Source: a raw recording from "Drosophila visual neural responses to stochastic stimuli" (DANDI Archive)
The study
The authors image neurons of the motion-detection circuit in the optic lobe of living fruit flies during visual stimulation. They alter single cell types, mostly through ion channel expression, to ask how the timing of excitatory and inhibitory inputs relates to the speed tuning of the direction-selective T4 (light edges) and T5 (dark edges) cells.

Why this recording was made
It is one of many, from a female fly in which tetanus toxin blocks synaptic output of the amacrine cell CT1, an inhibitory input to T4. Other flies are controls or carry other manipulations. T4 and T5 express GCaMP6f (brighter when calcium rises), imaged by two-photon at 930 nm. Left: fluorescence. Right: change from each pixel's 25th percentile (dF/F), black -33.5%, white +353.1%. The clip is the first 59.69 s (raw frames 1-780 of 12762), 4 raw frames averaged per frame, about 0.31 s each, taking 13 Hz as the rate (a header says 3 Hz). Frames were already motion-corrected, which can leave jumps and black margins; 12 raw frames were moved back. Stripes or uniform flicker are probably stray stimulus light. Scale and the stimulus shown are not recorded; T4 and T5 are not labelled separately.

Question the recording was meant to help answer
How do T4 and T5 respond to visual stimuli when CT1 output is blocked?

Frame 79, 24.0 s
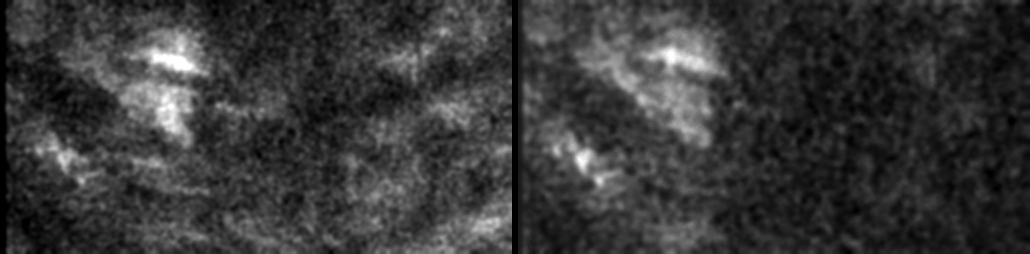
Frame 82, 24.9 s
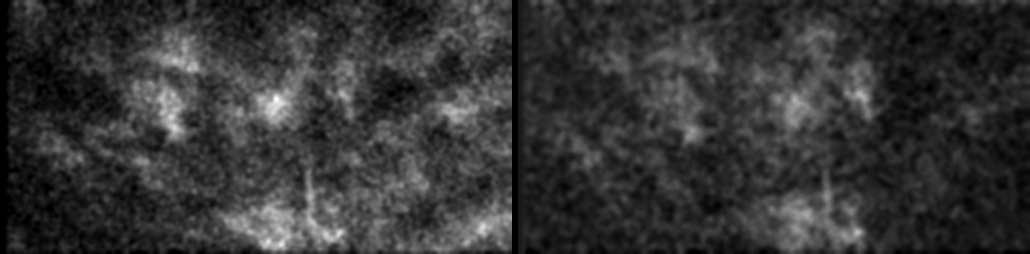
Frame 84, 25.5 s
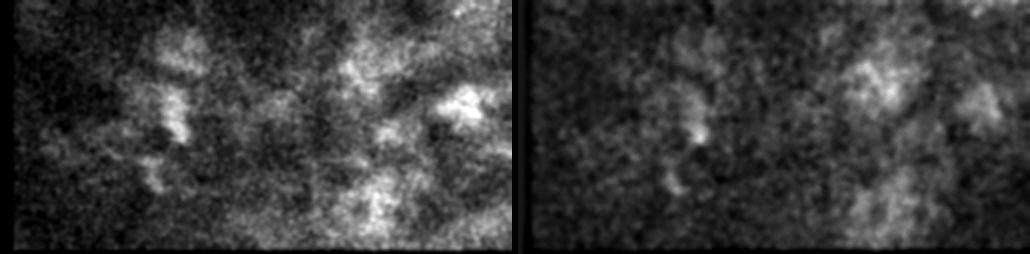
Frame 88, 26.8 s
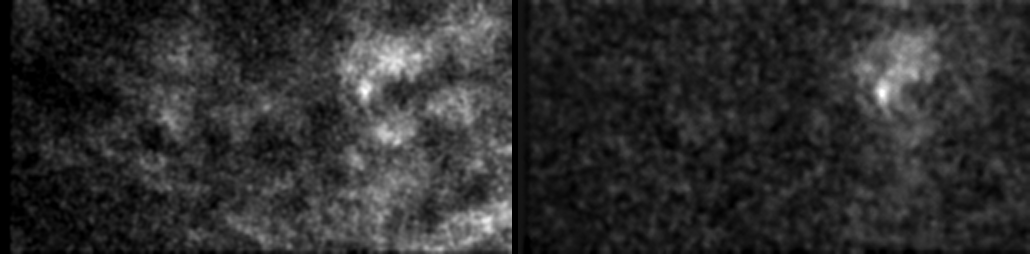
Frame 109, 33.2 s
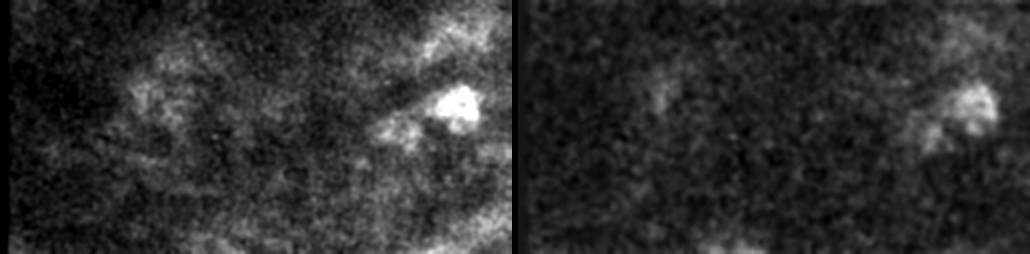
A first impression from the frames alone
The same upper processes respond strongly to both probable dark-edge sweeps despite opposite directions, while the probable light-edge sweeps use more separate strips. Seen: near 24.0 s an upper bar and wedge come close to the top of the dF/F range. At 47.4-47.7 s a lobed patch and bar in nearly the same place do so again, although activity now travels the opposite way. The first and third sweeps ran mainly along neighbouring strips with little overlap. Established: CT1 is the only inhibitory columnar input to T5 dendrites (PMC6338461), while T4 has other inhibitory inputs as well. Inference: if sweeps two and four are dark edges, blocking CT1 may erode direction selectivity in T5 more than in T4. A simpler alternative is that the upper tissue is lobula, where T5 dendrites of all four direction subtypes intermingle, so overlap would occur in controls too. Moderate signal in the upper tissue during the third sweep shows that the polarity split is not absolute.

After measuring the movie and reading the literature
Same tissue answers two opposite motion sweeps
In one fly with an inhibitory cell type silenced, one patch of motion-detecting tissue lit up for two sweeps moving in opposite directions, but an unmanipulated fly showed similar overlap in another pair of sweeps, so it may simply reflect intermingled dendrites of cells that prefer different directions.

T4 and T5 cells each come in four subtypes, one per cardinal direction. Their axons are sorted by direction in the lobula plate; their dendrites, in medulla and lobula, overlap densely. Which compartment is imaged decides whether opposite motions light the same place.

The decisive tests cannot be run: the stimulus is not stored, no marker identifies the layers, no control has a matched site, and single cells are not resolved. What follows is one pass per sweep, in the first 780 of 12762 raw frames.

The overlap itself is real in this movie. Two sweeps run one way and two the other. The upper bar reached 210% and 275% dF/F in sweeps 2 and 4 and the wedge 260% and 178%, against 31-67% in sweeps 1 and 3. Top-5% active pixels overlap at 0.29, reached by none of 400 shifted maps, and latency reverses within the shared pixels (0.94 and -0.94). Averaging four frames cannot merge sweeps over 20 s apart, and mean maps agree with maximum maps (0.38). Registration is good to about 2 px. The hottest spots in the bar and wedge do differ, however (overlap 0.12).

The contrast with the other sweeps is overstated. Sweeps 1 and 3 use separate strips over most of the field (0.02), but share a bottom patch at 284% and 180%. Pairing of strips by direction is only a trend here (p 0.08), though clear in control rec_15982480 (0.25 and 0.24).

Does it depend on CT1? The same pair of sweeps overlaps strongly in 1 of 3 CT1-blocked movies; the other two are at chance, with weak activity. In controls that pair reaches 0.13, 0.01 and 0.01, so this movie is the highest of six, which favours a CT1 effect. Against one, control rec_15982172 has equally strong overlap between opposed sweeps 1 and 3 (0.32), including a strip where activity reverses. A second control shows 0.24, but only 6 of 13 frames of one sweep are usable; the third shows none. Overlap of opposed sweeps therefore does not require CT1 block, in at least one fly. Whether block increases it is untested.

The simplest account is dendritic neuropil holding opposite subtypes (about 70%), an inference from anatomy and that control. Loss of T5 selectivity stays possible (about 12%), since CT1 is the only inhibitory columnar input to T5 dendrites. Terminals isolated by direction and polarity, as used for C2 and C3, would test it. The source paper was unavailable, so whether it reports this is unknown.

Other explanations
1. CT1 block erodes direction selectivity of T5 (about 12%). For: CT1 is the only inhibitory columnar input to T5 dendrites; 2 v 4 overlap is highest in this movie of 6; fine pattern matches (high-passed r 0.72). Against: an unmanipulated fly overlaps equally in another opposed pair; 2 of 2 further CT1-TNT flies show none, though weakly active. Untested: matched lobula site, known polarity.
2. Pooled or out-of-focus signal from adjacent direction-sorted layers (about 8%). For: pixels pool many neurites; hottest spots in the box differ (IoU 0.12). Against: sweeps 1 and 3 stay separate a few pixels apart (IoU 0.02). Untested: no point-spread measurement.
3. Misregistration, averaging or projection (about 1%). Against: key-frame shifts at most 2 px, maximum and mean projections agree, sweeps are over 20 s apart.
4. All sweeps of one polarity, so no dark/light split (about 5%). Against: sweeps 1 and 2 run the same way but the bar reaches 31 v 210%. A change of stimulus speed or contrast is equally possible and untested.
About 4% is left for causes not considered.

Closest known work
Nearest: PMC12724164 (opened passages): T4 and T5 dendrites of all subtypes overlap densely in medulla and lobula. Same: predicts overlap at dendrites. Differs: anatomy, not activity. Left as new: nothing established, only an untested possibility that CT1 block adds to the overlap.
PMC7069908 (opened passages): review; opposite subtypes in every column, axons sorted by direction, ON and OFF cells sharing layers. Differs: no CT1 block.
PMC6338461 (opened passages): CT1 is the only inhibitory columnar input to T5 dendrites, about 60 synapses per column for T5 and 15 for T4, equally to a-d. The first reader cited it correctly. Differs: no physiology.
PMC6917495 (opened passages): T5 selectivity is modelled better with local inhibition, CT1 a candidate. Differs: no CT1 block.
PMC13211874 (opened passages): blocking C2/C3 affects T4/T5 direction selectivity, measured per pixel and terminal in lobula plate. Same: the type of test needed. Differs: C2/C3, not CT1.
PMC8371135 (opened passages): CT1 gives T5 inhibition to OFF and disinhibition to ON. Differs: not about opposed sweeps.

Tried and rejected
Projection as the cause: mean maps overlap more (0.38) than maximum maps (0.29), so it was rejected. Misregistration: rejected. A general polarity asymmetry: not upheld, since the bottom patch is shared by 1 and 3, and 1 v 3 overlaps more than 2 v 4 in rec_15982172 and rec_15983414. My earlier statement that 2 of 3 controls show the overlap was narrowed to 1 clean and 1 tentative after excluding jump frames. My earlier statement that this movie's lower strips pair by direction was weakened to a trend (p 0.08). The control strip at x 175-207 of rec_15982172 does not show reversed latency for 1 v 3 (0.40 and 0.65) and is not used as evidence. The measure finds clear cases both ways: rec_15982480 1v3 IoU 0.00, 1v2 0.25. The first registration script failed and was replaced.

